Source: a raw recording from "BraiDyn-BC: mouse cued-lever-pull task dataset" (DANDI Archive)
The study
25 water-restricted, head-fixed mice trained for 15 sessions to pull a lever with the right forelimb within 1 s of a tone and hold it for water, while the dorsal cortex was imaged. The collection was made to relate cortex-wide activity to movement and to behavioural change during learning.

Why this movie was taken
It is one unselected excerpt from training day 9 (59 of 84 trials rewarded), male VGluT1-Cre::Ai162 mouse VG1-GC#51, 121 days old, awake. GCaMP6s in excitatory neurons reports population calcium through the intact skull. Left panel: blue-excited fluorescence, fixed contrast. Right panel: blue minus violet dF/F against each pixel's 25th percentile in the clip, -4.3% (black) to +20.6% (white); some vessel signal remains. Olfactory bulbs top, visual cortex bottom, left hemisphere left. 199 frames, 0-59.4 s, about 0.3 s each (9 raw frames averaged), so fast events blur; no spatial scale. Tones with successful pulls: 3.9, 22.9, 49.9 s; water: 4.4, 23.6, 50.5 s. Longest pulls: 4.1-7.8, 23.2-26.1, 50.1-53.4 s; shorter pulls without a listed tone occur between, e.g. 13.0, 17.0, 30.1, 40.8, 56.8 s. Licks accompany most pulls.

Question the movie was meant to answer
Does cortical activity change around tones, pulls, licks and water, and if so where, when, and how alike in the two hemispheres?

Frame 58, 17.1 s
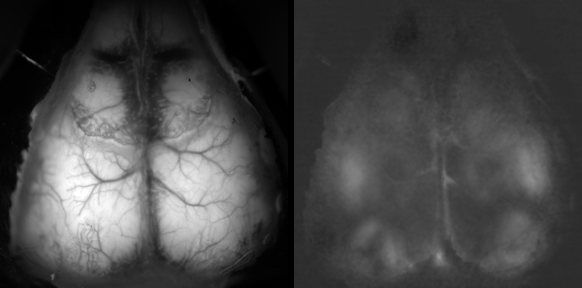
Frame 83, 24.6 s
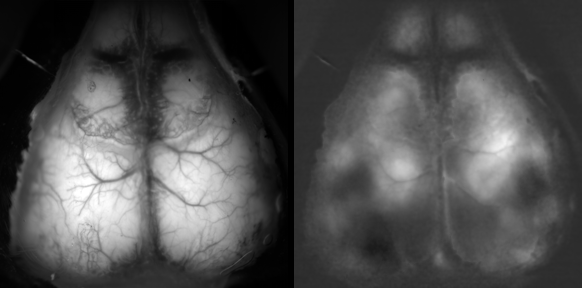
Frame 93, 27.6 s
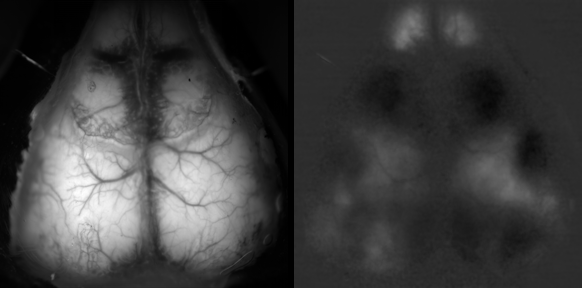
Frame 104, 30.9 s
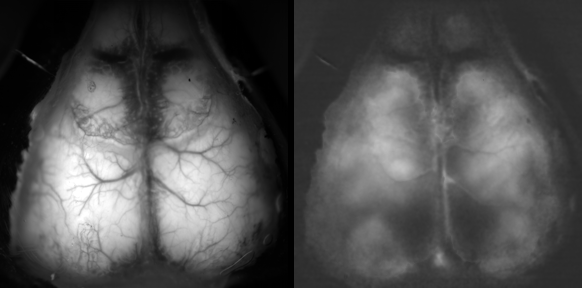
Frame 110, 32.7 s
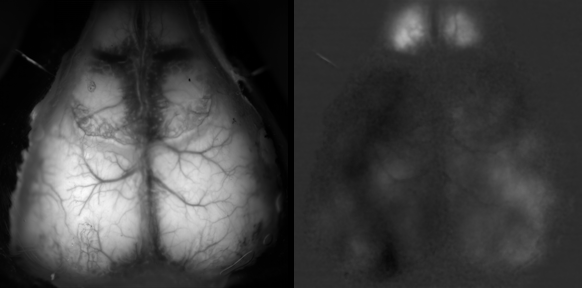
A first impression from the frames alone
Frontal cortex is active while limb somatosensory cortex drops below baseline in a still mouse, about 1-2 s before a successful trial. At 21.9 s both frontal areas form compact bright patches, while both limb somatosensory areas fall to the bottom of the display with area-shaped outlines. The notes place this at 21.0-22.2 s, before the 22.9 s tone, with the animal nearly still and no pull or lick. At 24.6 s, during the hold, the same limb areas are among the brightest. This looks like an actively opposed state rather than general quiet. It could be a withheld or prepared movement with sensory gating, or simple loss of limb feedback during stillness. Delayed, imperfectly corrected blood signal after the earlier activity could deepen the low. The cortex was quiet before the first tone, so this state is not required for success.

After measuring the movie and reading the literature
Front of cortex active, limb area quiet
About two seconds before one rewarded trial the front of a nearly still mouse's cortex was active while its limb-sensing cortex was quiet, but the same mouse showed this map in eight bouts during one minute of rest with no task, so it is not specific to a successful trial.

Not testable here: what drives the frontal activity (no face or paw video), and whether it predicts reaction time (three tones). Those claims are left open.

What is seen: from 20.7 to 23.4 s both frontal areas rise while both medial limb areas are low; at 21.0-22.5 s frontal is +7 to +11% and limb about -3.7%. It is bilateral, insensitive to moving the regions, without image shift, and present in blue light alone. Averaging or subtraction did not create it. Subtraction does deepen the limb low: regression, the authors' kind of correction, gives about -2.4%, and up to 57% of limb samples sit at the black floor. In blue, limb cortex reached its trough before frontal cortex rose, so active opposition is not supported.

Is it tied to a successful trial? No. The same mouse, at rest with no tones or reward, shows the map in 8 bouts within 59 s (pattern r up to 0.91). Among low-movement frames there, it is as common far from pulls (16 of 88) as just before one (4 of 21). High contrast precedes 1 of 5 rewarded tones and 2 of 12 unrewarded tones, both missed. Two cautions: two of the 8 rest bouts drop out under regression correction, and thresholds were chosen after looking.

Is it just stillness? Partly. Limb signal correlates positively with body load in 6 of 6 movies, clearly in 5, which fits loss of limb signals at rest. But in the same mouse's pre-training rest clip none of 72 low-load frames qualify and all 11 loose matches lie in higher-load bins; one task mouse shows none; and in the main clip frontal activity rises with load (+0.63). So low movement does not explain the frontal half.

Is it waiting for the cue? This remains possible. Contrast before tones exceeds matched pull-free windows in all 3 task movies, one marginally. The samples are small and overlapping, the main clip's value rests on the bout that was picked, and only 3 of 17 tones exceed contrast 5. I therefore give anticipation 25% and a spontaneous, mostly low-movement state 60%.

The nearest paper opened, PMC9671502, reports reduced movement and informative limb cortex seconds before self-paced pulls, but motor inhibition rather than frontal activation. PMC8285666 reports focal frontal activity in movement-free delays. The source passages do not describe this state, and its Fig. 7c could not be viewed. What is left as new is modest: this specific map, recurring in and out of the task in one mouse, with two other mice showing similar maps.

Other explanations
1. Anticipation of, or waiting for, the cue (25%; can coexist with the main explanation). For: pre-tone contrast averages 5.2, 2.6 and 1.0 in the 3 task movies (circular-shift p 0.025 each); against matched windows with no pull for 2.8 s it is nominally higher in main (5.2 vs -0.5, p<0.001), rec_16130707 (1.0 vs 0.3, p 0.027) and marginally in rec_16130687 (2.6 vs 0.2, p 0.051). In main, 2 of 3 tones but 0 of 9 pulls without a listed tone are preceded by contrast >5 frames or a mean of 4.8 or more. Limits: only 14, 10 and 6 overlapping matched windows, so p is optimistic; the main result rests on the very bout that was picked. Against: 3 of 17 tones have pre-tone contrast >5; the map occurs at rest. At 49.5 s the rise is within 0.4 s of the tone and a small timing error would make it tone-evoked.
Link to success: not supported. Contrast >5 precedes 1 of 5 rewarded tones (12.4; the others 4.8, 1.7, 0.7, -1.6) and 2 of 12 unrewarded ones (6.1 and 9.5, both missed, rec_16130687).
2. Orofacial, whisker or postural movement not caught by the sensors drives the frontal part (about 10% as the whole cause; it may contribute more). Active band extends to lateral, face-like cortex in frames 71-73. Untestable without face video.
3. Active opposition or sensory gating (under 5%): limb trough precedes the frontal rise; limb and frontal correlate positively here (0.45 corrected, 0.67 blue), although negatively in rec_16130910 (-0.33; blue -0.25).
4. Blood-signal artefact as whole cause (under 3%): rejected by blue-only data; it does deepen the limb low.

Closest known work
Nearest: PMC9671502 (Mitelut 2022, passages read), self-initiated lever pulls under wide-field imaging. Same: body movement decreases in the seconds before a pull, and limb somatosensory cortex is generally the most informative single area. Differs: average motor-cortex inhibition from about -5 s, not frontal activation; no cue.
PMC8285666 (Esmaeili 2021, passages read): focal ALM/secondary motor activity in delays without preparatory movement, and transient orofacial sensorimotor suppression. Differs: cue-evoked, orofacial rather than limb.
PMC8186564 (Orsolic 2021, passages read): motor-cortex recruitment without overt movement, modulated by temporal expectation; stimulus-driven.
PMC6510533 (eLife 2019, abstract only, not opened): ongoing fluctuations without overt behaviour are largely bilateral.
Left as new: only the specific frontal-high, limb-low map recurring at rest and in the task in this mouse, described in few movies.

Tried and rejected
Frame duplication, image shift, ROI placement and violet-only origin. General pull preparation: of 12 pulls in main, only those at 23.2 s (12.2) and 50.1 s (6.0) follow a raised contrast; the other ten are -2.8 to 2.1. My first comparison set low-load frames far from pulls against all frames near pulls, which was unfair; it is replaced by the low-load-only one. Main has only 1 low-load frame more than 4 s from a pull, so this test cannot be run there. Reaction time cannot be tested with 3 tones. Percent scales depend on each clip's baseline, so counts are not comparable in absolute size; load is relative to each session's average.

